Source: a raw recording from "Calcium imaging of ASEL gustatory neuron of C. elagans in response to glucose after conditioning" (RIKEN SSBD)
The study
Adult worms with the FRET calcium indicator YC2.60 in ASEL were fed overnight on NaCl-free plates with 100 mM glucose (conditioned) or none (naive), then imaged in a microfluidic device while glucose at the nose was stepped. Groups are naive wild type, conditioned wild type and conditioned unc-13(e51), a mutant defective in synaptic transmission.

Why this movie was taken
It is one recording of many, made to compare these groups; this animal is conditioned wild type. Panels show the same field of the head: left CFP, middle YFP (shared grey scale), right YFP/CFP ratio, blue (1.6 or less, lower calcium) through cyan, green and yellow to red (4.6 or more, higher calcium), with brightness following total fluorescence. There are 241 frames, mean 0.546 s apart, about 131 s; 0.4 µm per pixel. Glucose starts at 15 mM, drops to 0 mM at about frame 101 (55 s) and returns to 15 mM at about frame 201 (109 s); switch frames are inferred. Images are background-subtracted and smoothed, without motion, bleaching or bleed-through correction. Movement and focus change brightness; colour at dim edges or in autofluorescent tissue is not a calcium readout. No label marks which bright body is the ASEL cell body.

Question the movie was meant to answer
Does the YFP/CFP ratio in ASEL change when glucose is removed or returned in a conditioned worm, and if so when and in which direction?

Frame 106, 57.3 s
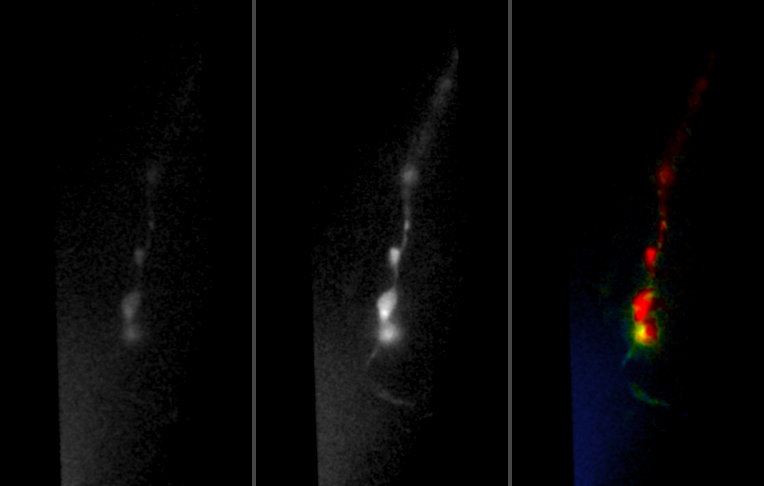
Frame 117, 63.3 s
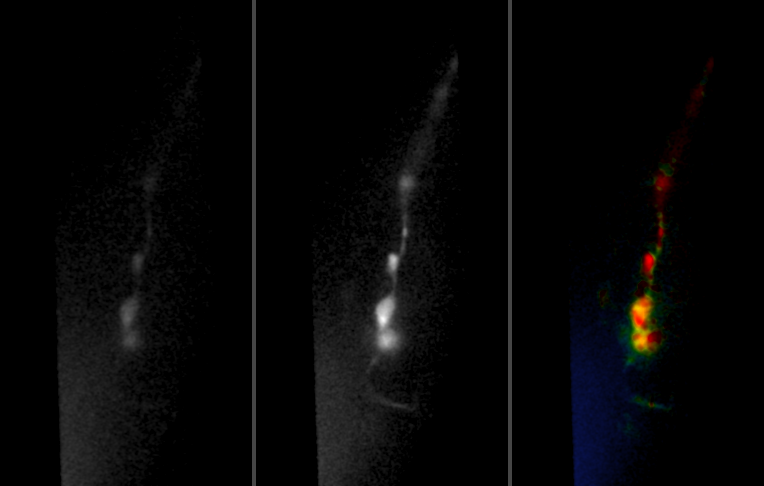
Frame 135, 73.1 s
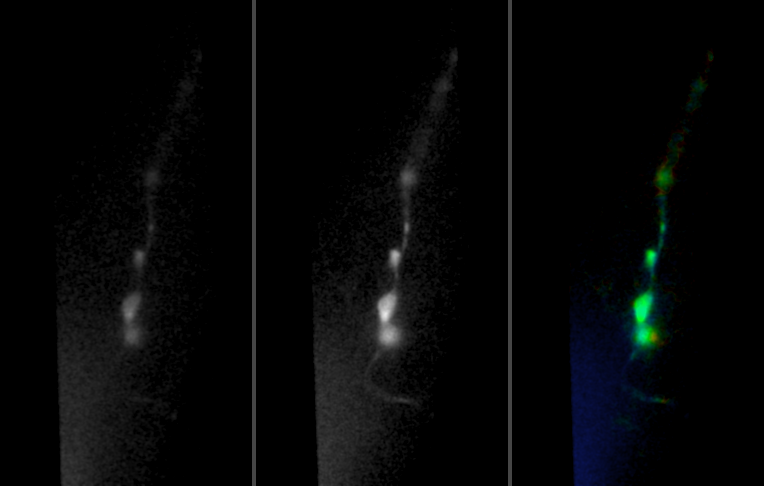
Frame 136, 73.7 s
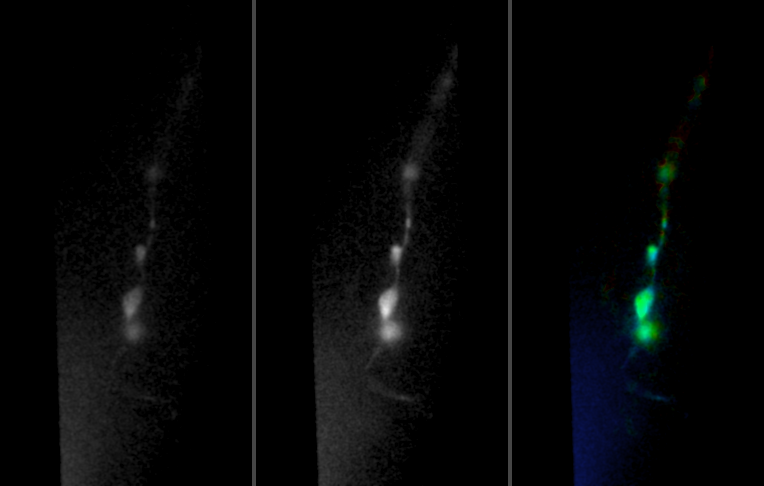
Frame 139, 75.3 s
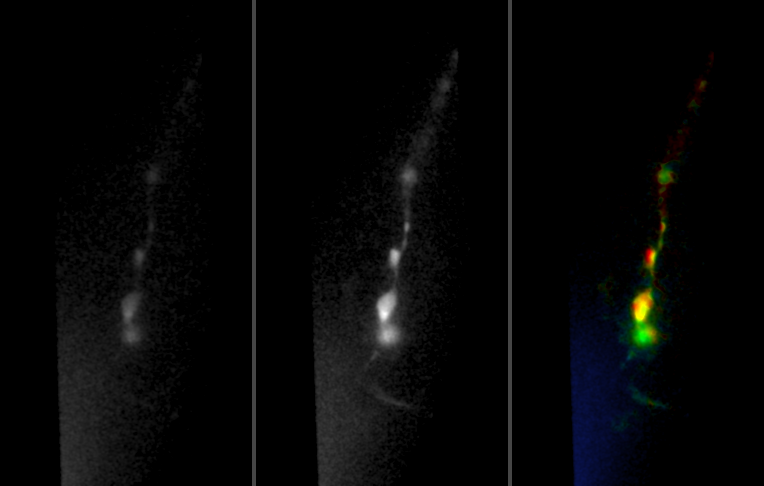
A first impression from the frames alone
The first elevation after glucose removal fills the whole labelled chain; the later ones are strong only in its middle. Seen: at 57-63 s the forward bead, near dendrite, small body, front body and rear body all reach or approach the top of the ratio scale. In the later elevations (75.3, 78.6, 81.9, 85.7, 89.5, 97.2, 101.0 s) the front body is again high and the small body and near dendrite are often at the ceiling. The forward bead stays mid-range apart from ragged edges, and the rear body's centre is mid-range. Inference: the first response may be driven from the sensory ending and invade every compartment. The later ones may start near the soma or proximal dendrite, through intrinsic excitability or synaptic/peptide input, and spread less far. A simpler reading is that the end compartments are slow or contaminated and follow only the longest elevation, or that the front body's own smaller later peaks are compressed elsewhere. The notes mention lag but not this difference between first and later events.

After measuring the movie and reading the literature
Later calcium rises also reach the dendrite tip
In one worm's taste neuron, all three later calcium rises after glucose removal ran out along the dendrite towards the nose just as the larger first one did, so they are not confined to the middle of the cell; a bead and a rear body read somewhat high in the first rise, for a reason not settled here.

The tests that would decide the mechanism, calibration of indicator saturation, faster imaging and proof that the labelled parts are one cell, could not be run. What follows concerns one worm, one first elevation and three later ones.

The first reader saw the forward bead and rear body reach the top of the scale only in the first calcium rise after glucose removal, and proposed that it starts at the sensory ending while later ones start near the soma and spread less far.

The difference in bead and rear is partly real. The bead averaged 4.83 in the first elevation and 3.55-3.77 in the later three; the rear body 4.45 and 3.50-3.75; the front body 4.63 and 4.05-4.14. Relative to a linear prediction from the front body they were 0.69 and 0.45 too high in the first and within 0.14 in the others. A slow filter does not remove this at the peak. The evidence is softer than it looks: grouped into runs of frames, the matched comparison gives p = 0.09 and 0.04; the rear excess disappears if the sensor saturates near 5.0, and the bead's shrinks but persists unless front and bead have different maxima.

The spatial claim fails. The bead is not the end of the neuron. Labelled dendrite continues about 50 µm towards the nose, and it rises in three of three later elevations, from about 3.6 to 5.5-5.9, whichever background is used. The signal is dim, so absolute values are insecure, and its sham strips pick up stray light. The dendrite too is disproportionately high in the first elevation, which speaks for a first event that is stronger towards the nose, or for compressed reading in the body. It does not speak for a different start site: bead and tip reach half-rise after the front body in the first elevation, and half-second frames cannot resolve the order.

The simplest account is one whole-chain signal, largest at first, read through parts with different range and lag and shown on a clipped colour scale. The chain-wide spread is seen; saturation as the cause of the leftover excess is inference.

No other opened movie has repeated elevations (0 of 5). Three of four measurable ones, including an unc-13 mutant, show an early forward excess; one does not. In two of the three it rests on extrapolating beyond the fitted range.

The source paper reports ASEL's sustained response to glucose removal, from cell bodies only. Earlier work shows that ASEL carries NaCl-evoked signals from cilium to soma. What remains new is small: repeated elevations spanning the neuron in one worm, and an unexplained bead excess.

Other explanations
1. First response starts at the sensory ending, later ones near the soma and spread less far: about 5%. Against: dendrite beyond the bead rises in 3 of 3 later elevations. In E1 the bead and tip reach half-rise after the front body (102.8 and 103.0 vs 102.0) and the small body before it (101.6). For: distal dendrite and tip have their own E1 excess, and in E2-E4 the tip's noisy half-rise follows the front in two (138.9, 177.0 vs 138.0, 174.9) but not in E3 (157.4 vs 158.0). Frames of 0.55 s cannot place a start site in any event.
2. Slow filter of the front trace alone: about 10%. It removes most of the tail but leaves +0.56-0.61 (bead) and +0.22-0.26 (rear) at the peak.
3. Focus, motion or clipping as cause of the E1 excess: under 5%. Bead brightness drifts slowly from about 0.8 to 1.2 with no step tied to E1.
4. True extra calcium in bead, and perhaps rear, in the first event: about 20%, not separable from uncalibrated saturation. The two resemble each other (rear-to-bead residual +0.20 in E1, null up to 0.11), which could mean a second, out-of-focus labelled structure; untested.

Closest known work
PMC6401061 (opened by keyword), nearest in mechanism: in ASEL, NaCl at the nose gives all-or-none depolarisation, calcium enters cilia through TAX-2/TAX-4, and EGL-19 carries the signal along the dendrite to the soma. Same: signal spanning ASEL from nose to soma. Different: NaCl increase, and cilia and soma are compared; no repeated elevations in the passages read.
PMC10503759 (opened), the source: same experiment, cell body only.
PMC8429449 (abstract only): plasticity of ASE and ASH salt responses, not compartments.
Left as new: only that, in one worm, repeated elevations during glucose absence also span dendrite and bodies, with an unexplained bead and rear excess in the first.

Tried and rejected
Tests run: static and filtered fits; null windows; matched levels; block-level matching, leave-one-event-out, saturation sensitivity, alternative backgrounds and sham strips. Leave-one-event-out leaves bead +0.55 in E1 and -0.21, -0.29, -0.09 in E2-E4; rear +0.22 and 0.00, -0.12, -0.13.
Against a firm bead/rear effect: with mid or distal dendrite as reference the E1 excess falls to +0.42 or +0.34 (bead) and +0.22 or +0.12 (rear; the last within null).
Against full certainty about the dim dendrite: sham strips 14 px aside carry under 20% of its YFP; nearer the bead (rows 100-150) they show the same response, as scattered dendrite light would, and near the tip they are nearly empty (3-6%) and erratic.
Could processing create it? The 8-bit gamma display, smoothing and frame-wise background subtraction can shift absolute ratios of dim parts; smoothing can mix front and rear (about 11 µm apart). Clipped colour did create the reader's contrast in part. None readily makes the dendrite follow all four elevations and return to the common floor. Raw camera data were not available.
Not possible here: calibration, faster imaging, cilium or unc-31 mutants, cell identity.

